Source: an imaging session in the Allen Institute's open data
# A motor cortex neuron that meets a harder task by staying active longer

A mouse was moving a water port with the activity of one neuron in its motor cortex. Between the third and fifth trials, the experimenter made the port almost seven times less sensitive to that neuron, and its journey came to take about three times as long. The neuron's signal did not grow much larger. It rose to about the same level as before and stayed up roughly twice as long, until the port was within reach of the tongue. It did so on the first hard trial, and on most trials for the remaining 14 minutes.

These episodes of sustained activity, called bouts here, existed before the task began. During the task they came more often, frequently started at the cue, and ended as licking began. Around them ran a loose sequence of other cells, including one that fired when a bout was under way and the port had come about two thirds of the distance. The session looks like a circuit putting an existing action to use, with little sign of it building a new one. All of this comes from 21 hand-picked cells in one mouse on one afternoon.

## The circuit and the task

The cells lay 125 µm deep in primary motor cortex, in the upper part of layer 2/3, in a year-old male mouse. Excitatory neurons carried the calcium indicator GCaMP6s and were imaged about 19 times a second. Activity is given as ΔF/F, the fractional rise in fluorescence above baseline, so 1.0 is a doubling. The signal outlasts the spikes that cause it, and firing will have ended somewhat earlier than the times given here.

On each trial the port withdrew and a sound cue played. Whenever one chosen cell, the conditioned neuron, rose above a threshold, the port stepped toward the mouth, faster for more activity. Nine steps covered the 6 mm to the reward position, though the tongue usually first touched the port after the eighth. If the port arrived within 10 seconds, a lick released water. The next trial waited until the neuron had stayed below threshold for half a second. The mouse succeeded on 58 of 71 trials. Unless stated otherwise, numbers refer to the 54 successes at the final, hard setting.

The mouse already knew the game. In the preceding quarter of an hour it had won 43 of 44 trials for which no cell traces are available, probably with two other cells of this group in control. After each trial the signal was blanked for about two seconds, in a period the rig reserved for light stimulation. These are the gaps in the figures.

Other work gives the usual outcome of this task. Daie and colleagues (2026, bioRxiv preprint) found that the conditioned neuron roughly doubles its response over 40 trials while most neighbours change little. They chose cells that were weakly engaged at the start of trials, and the port typically made most of its journey in a burst in the last second. The neuron here was engaged from the first trial and brought the port in steadily over about three seconds.

## The conditioned neuron changes the length of its bouts

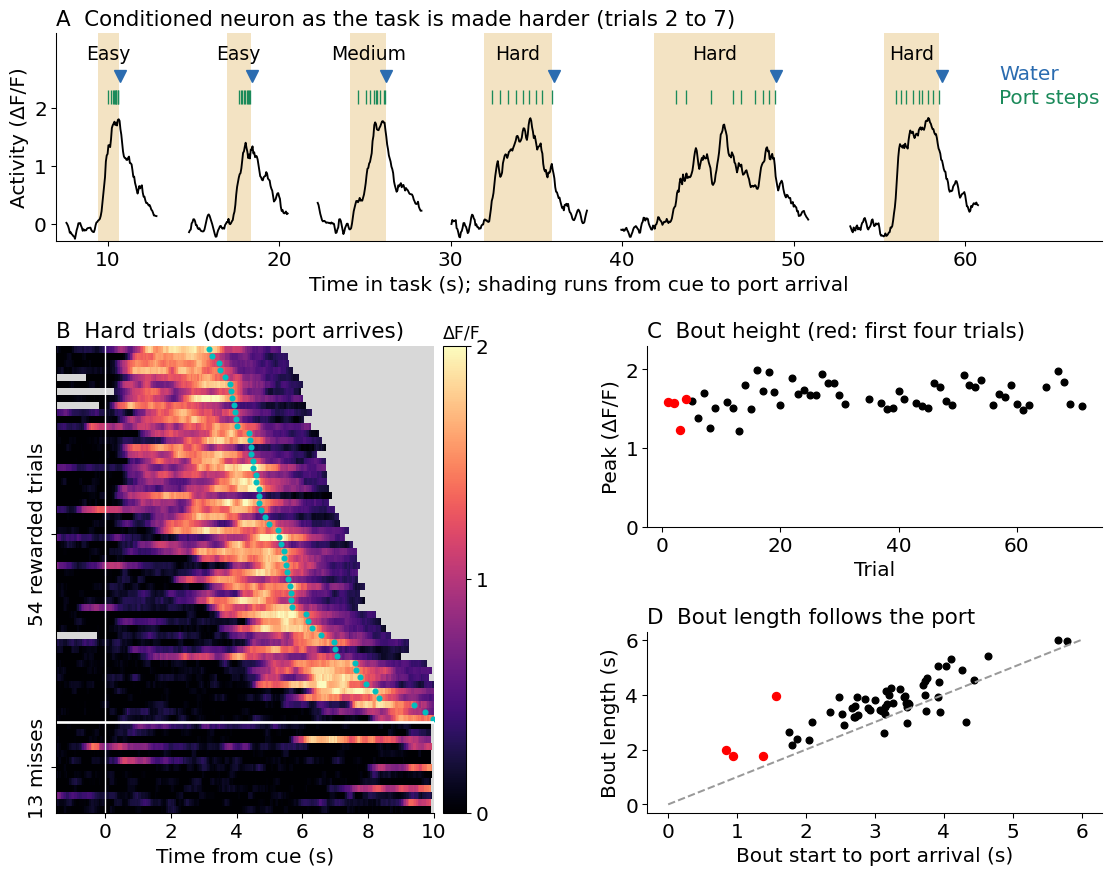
On trials 2 to 4, bouts lasted 1.8 to 2.0 seconds, measured from their start until the signal fell to half its peak. On trial 5, the first at the hard setting, the bout lasted about 3.6 seconds, and on trial 6 about 6 seconds. The median for hard trials was 3.7 seconds. Height barely moved. The peak, averaged over one second, was 1.5 on the first four trials and 1.7 afterwards, and it varied by only 10% from one hard trial to the next.

The end of a bout followed the port. Each extra second of travel added 0.8 seconds to the bout, and the signal fell to half a median of 0.5 seconds after arrival. Part of this is built into the task, because the port cannot arrive unless the cell stays active. But nothing forced the short bouts on easy trials.

The end followed the first lick more closely still, with a scatter of 0.34 seconds against 0.48 around arrival. On trial 1, the high red point in panel D, the port arrived quickly, the mouse did not lick for more than a second, and the bout ran on for about 4 seconds. On five hard trials the mouse began licking at least half a second before arrival, and each time the signal had fallen to half before any water came. The switch to licking, more than arrival or water, may be what ends a bout.

There was no sustained improvement. Neither bout height nor time to arrival showed a trend across hard trials (rank correlations 0.13 and 0.07). One stretch did look like learning. From trials 5–15 to trials 16–31, height rose from 1.5 to 1.8 and median arrival time fell from 6.0 to 4.7 seconds. Both then slipped partway back, and success went from 25 of 27 trials to 29 of the last 40, a decline that could be chance.

The likely mechanism is feedback. The mouse holds some action until the port is within reach, and the neuron is active for as long as the action lasts. That would cope with a harder task at once, with no synaptic change. The evidence for the switch rests on only three or four early trials, however. Peaks also crowded just under a limit of 2.0, so a ceiling in the indicator could be hiding changes in firing rate.

## Misses are mostly failures to start

Bouts were tied to the cue, but loosely. Twenty-one began in the first second after a cue, where about seven would be expected by chance, and a bout was about twice as likely to start then as in any later second of waiting. Yet on 24 of the 54 successes, the winning bout began more than 2 seconds after the cue, and one began after 8 seconds. Start time accounted for 86% of the variance in when the port arrived.

The 13 misses extend this pattern. In seven, the neuron produced no bout during the trial. In four, the bout began more than 5.5 seconds after the cue and time ran out. In two, brief bouts died away.

The cue often reached the circuit even when no bout followed. One neighbour, here called the lead cell, usually rose before the conditioned neuron, by a median of half a second. On 37 trials where the winning bout came late or never, the lead cell still gave a clear response to the cue on 18. Another cell gave sudden transients, up to a ΔF/F of 8, after 15 of the 71 cues. These occurred on misses as well as successes (4 of 13 and 11 of 58). Because the port withdrew just before the sound, either event could be the trigger.

On about half of the slow or missed trials, then, the weak link seems to lie between registering the start of a trial and committing to the sustained action. Fluctuating motivation is a plausible cause, but arousal was not measured. No cell's activity just before the cue reliably foretold the delay.

## The neighbours pass through a broad sequence

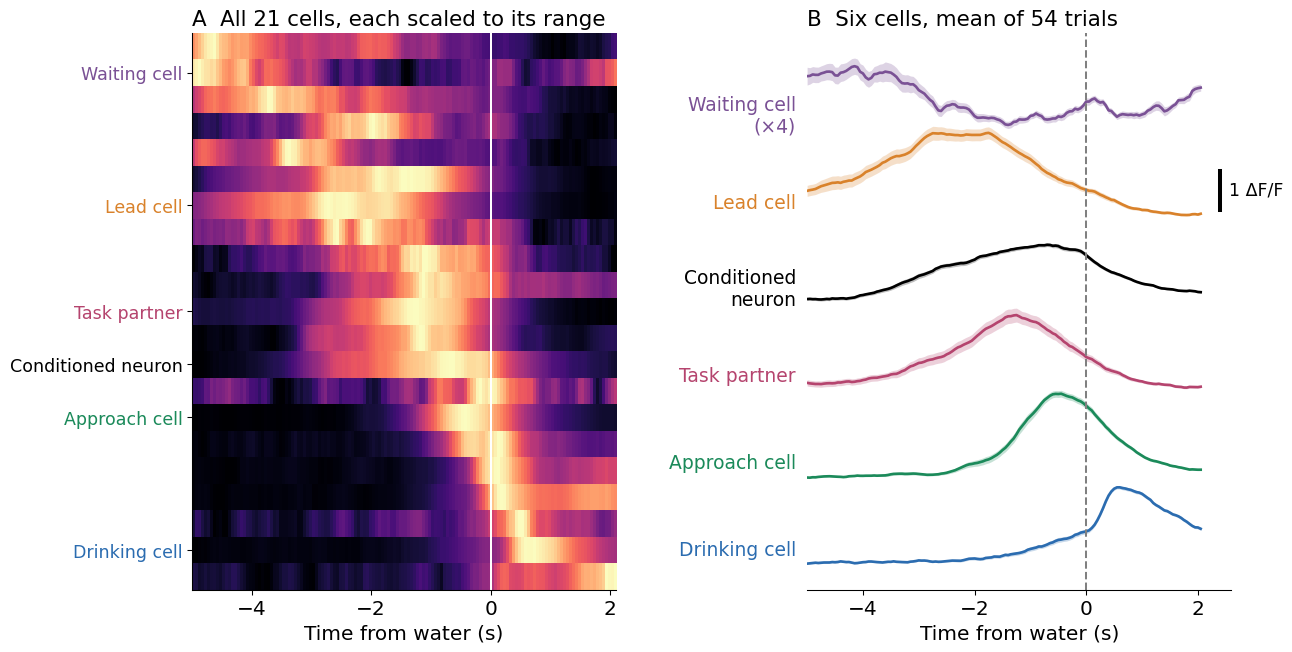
The conditioned neuron did not act alone. Eight of the other 20 cells rose on average in the first 1.5 seconds of its bouts, though only three rose strongly (by more than 0.3) on most trials. Averaged over trials, the lead cell had a broad peak about 2 seconds before water and was already fading while the conditioned neuron was still climbing. A cell called the task partner peaked about 1.3 seconds before water, and the conditioned neuron 0.7 seconds before.

Five more cells took over at the end. Two rose as the port drew near, 0.9 and 0.4 seconds before the tongue first touched it. Two reached half their peak within 0.15 seconds of that first touch. The last, the drinking cell, peaked 0.6 seconds after water, while the mouse licked about seven times a second.

The order of peaks across all 21 cells was almost identical in averages of odd and even trials (rank correlation 0.98). The heat map takes its order from one half of the trials and shows the other half. Single trials followed this order less closely (median 0.63, and 0.41 among the nine bout cells). What held was the succession of stages: the lead cell, the earliest late cell and the drinking cell peaked in that order on all 54 trials.

Not every cell took part. Two were clearly active at times but had no reliable link to cue, bout or reward. Two others showed only small average changes, 0.2 or less, which could be light from surrounding tissue.

Sequences that tile the trial are known from this task. Here the late cells kept time with the first lick more closely than with the start of the bout. The sequence is thus probably made of separate pieces, each set off by its own event, and not a single chain running on an internal clock.

## One cell fires as the port nears and licking is about to begin

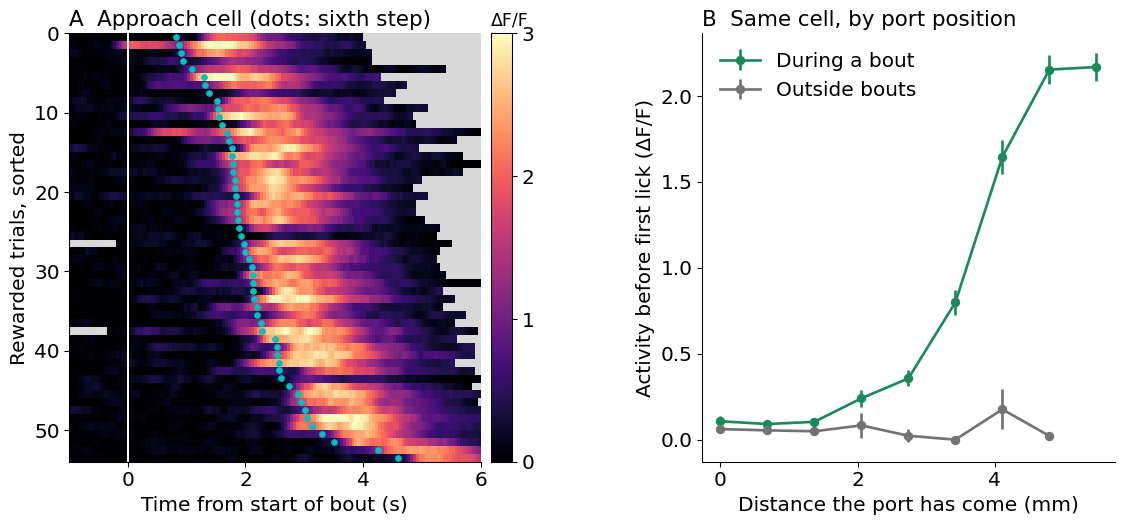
The earliest of the late cells, the approach cell, was the most surprising in the group. It fired on 53 of 54 successes, always before the first lick. On 51 of these it reached half its peak after the port had made five, six or seven of its nine steps, or 3.4 to 4.8 mm of travel. Its timing scattered by 0.31 seconds around the sixth step, against 0.84 seconds around the start of the bout. During bouts, port position predicted 65% of the variance in its activity on held-out trials, while elapsed time predicted 31%. On trials 2 to 4, when the port moved fast, the cell came on about a second after the bout's start, instead of the usual two.

A near port was not enough. During or just after six missed trials, the port stood five or more steps in while no bout was under way, for 15 seconds in all, mostly on two of those trials. The approach cell averaged 0.03 in those periods, against 1.5 during bouts with the port five or more steps in. A bout was not enough either. With the port three steps in or fewer, the cell averaged only 0.12 during bouts.

The pauses after misses offer a small further test, assuming the port stayed where it had stopped. Four times, a bout was under way when the blank lifted and the port had been left five or six steps in; three of these bouts had begun before time ran out. The approach cell fired strongly in three of the four (1.1 to 1.9), with no lick contact or water, and was quiet in the other, which was already fading. Once, with the port left at its far position, the cell stayed silent through a full-sized bout.

The cell may thus combine the animal's own action with the nearness of the goal. One guess is active touch: during a bout the mouse may reach out with whiskers or paw and meet the port once it is close enough. In the published version of this task, a pole on the port gives the whiskers such information, and whisker sensory cortex is known to drive whisker motor cortex (Sreenivasan and colleagues, 2016, Neuron), though this field is not known to lie in that area.

The start of licking explains the cell about equally well. Time left until the first lick predicted its activity as well as port position did, its onset was nearly as tightly tied to that lick (scatter 0.37 seconds), and on trial 1, when the port came early and the mouse licked late, the cell fired late. The small brain shift that accompanied drinking also began in the last second before contact, just as the cell came on. The mouth may already have been moving, and licks that missed the port would have gone undetected.

## A waiting cell is switched off

One cell ran opposite to the rest. It was active before the cue and during long waits, and fell quiet when a bout began. On the 21 successes with a wait of more than 2.5 seconds, its activity dropped from 0.59 just before the bout to 0.07 during it, falling on 19 of them. Time since the cue does not explain this. At the same moment in the trial, 2 to 3.5 seconds after the cue, it averaged 0.36 if the mouse was still waiting and 0.09 if a bout had started promptly. It also dipped briefly after the cue itself, even when the bout came late.

A second cell, active late in drinking and between trials, was also lower during bouts than before the cue, though this may simply be the decay of its earlier activity.

The waiting cell could be silenced by local inhibitory neurons that the bout recruits, or it could lose an input related to holding still. Layer 2/3 neurons in whisker motor cortex do hyperpolarize on average at movement onset (Sreenivasan and colleagues, 2016). Calcium signals from excitatory cells cannot separate the two explanations.

## The output is steady while its companions vary

The conditioned neuron's 10% variation in peak height stands out among the cells that shared its bouts. The other eight varied by 43% to 116%, the highest values belonging to cells that joined only some bouts. The lead cell's average during the port's travel ranged from 0.6 to 2.8 over the middle 80% of trials, while the conditioned neuron's ranged only from 1.0 to 1.5. The two were at most weakly related from trial to trial (rank correlation 0.24). The task partner's strength was unrelated to the conditioned neuron's, and the closest of the eight reached only 0.40.

Some of this variation came in runs. The lead cell and another early cell tended to be strong or weak together, and each resembled itself on the next successful trial (correlations 0.36 and 0.50, both beyond what shuffled trial order gives). The lead cell was weak for most of the first dozen trials, strong from trial 16 to 29, and almost absent on trials 60 to 62, all three of which still succeeded.

A full bout therefore did not need a strong response from the lead cell. A guess is that the mouse drifted among variants of a movement or posture, all of which engaged the conditioned neuron. Its steadiness need not be a product of conditioning. Success selects for large bouts (those outside the task varied by 22%), and a ceiling would flatten the differences that remain. The drinking cell, which controlled nothing, varied by only 13%.

## The bout and its lead cell also appear without the task

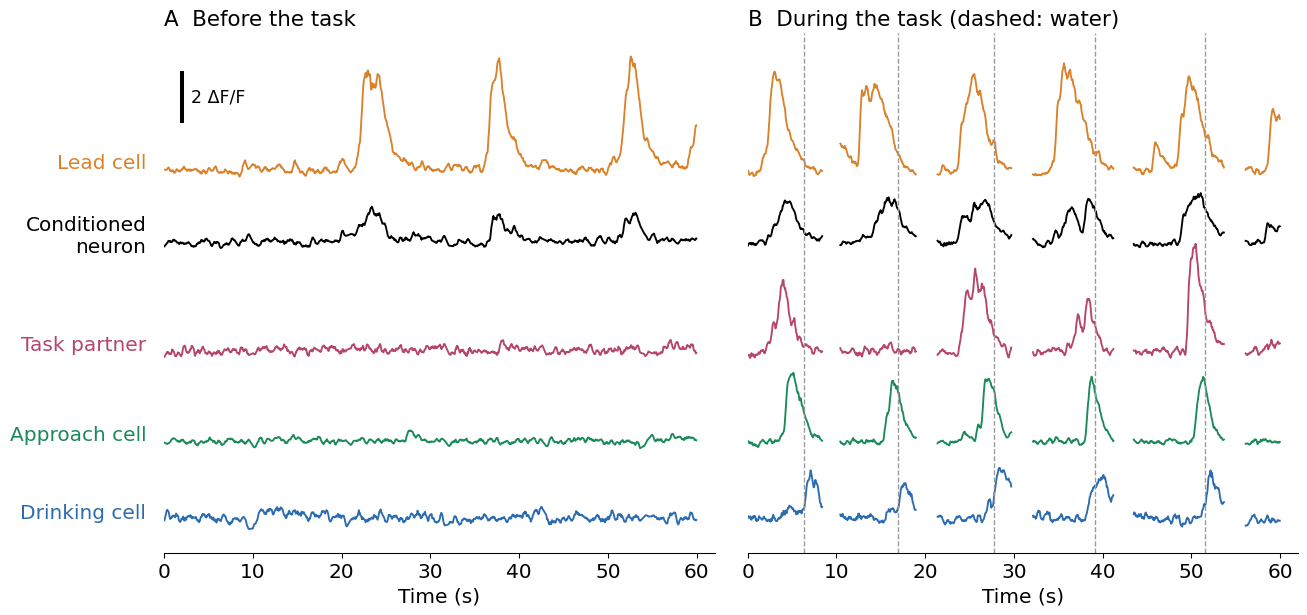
In nearly eight minutes of earlier recordings with no logged task, the conditioned neuron produced 14 bouts, or 1.8 a minute, against 4.8 a minute during the task. They were somewhat smaller (median peak 1.3, against 1.6 for all task bouts) and typically shorter than those on hard trials (2.4 seconds for the ten seen in full), though four ran for more than 4 seconds. The lead cell joined all 14. Its correlation with the conditioned neuron was actually higher outside the task, 0.75 against 0.49. The lead cell had itself been selected to control the port for the day's first 29 trials, but nine of the shared bouts came before those trials. Across all pairs of cells, the pattern of correlations was partly preserved between the two conditions (correlation 0.48, well above chance).

The end of the sequence was missing. The five approach, licking and drinking cells changed by 0.05 or less during these bouts, as expected if they need the port or licking. Some bout cells also dropped out. The task partner rose by only 0.14 during spontaneous bouts, against 0.93 during task bouts, and two other cells lost most or all of their response. The task partner had been selected as the controlling cell a few minutes before the recorded task, so its recruitment might be a remnant of that practice. It might equally reflect a movement that the mouse makes only when working for water.

The core of the rewarded pattern was thus available in advance, though training on earlier days could have built it. This fits the view, from monkey brain-computer interface studies (Sadtler and colleagues, 2014; Golub and colleagues, 2018), that fast learning largely reuses existing patterns of population activity. It does not rule out the local changes in connectivity that Daie and colleagues found when the task demanded something new of a cell.

## How far the evidence goes

The largest unknown is what the body was doing. No limb, whisker or pupil measurements were available, and the bouts may well accompany an ordinary movement. They are not the licking that collects the reward, which began about three seconds after they did.

Optical artefacts are an unlikely source of the main patterns. Brain position, sampled every two seconds, showed no net sideways shift at bout onset and explained 9% of the conditioned neuron's variance. It shifted by about 2 µm during drinking and explained 38% of the drinking cell's variance, so the reward-time signals are the least secure. Shared background light cannot produce cells that rise at different times while another falls, and the two faintest cells changed by 0.06 or less early in bouts, when the conditioned neuron rose by 1.0.

Whether light was delivered in the blanked periods is not documented, nor is the content of two brain injections the mouse had received months earlier. Similar blanks outside the task were followed by no detectable change in any cell, but a slower influence cannot be excluded. Finally, the experimenter chose these cells, probably for being bright and active, so the fractions given here describe this small group and not layer 2/3 as a whole.

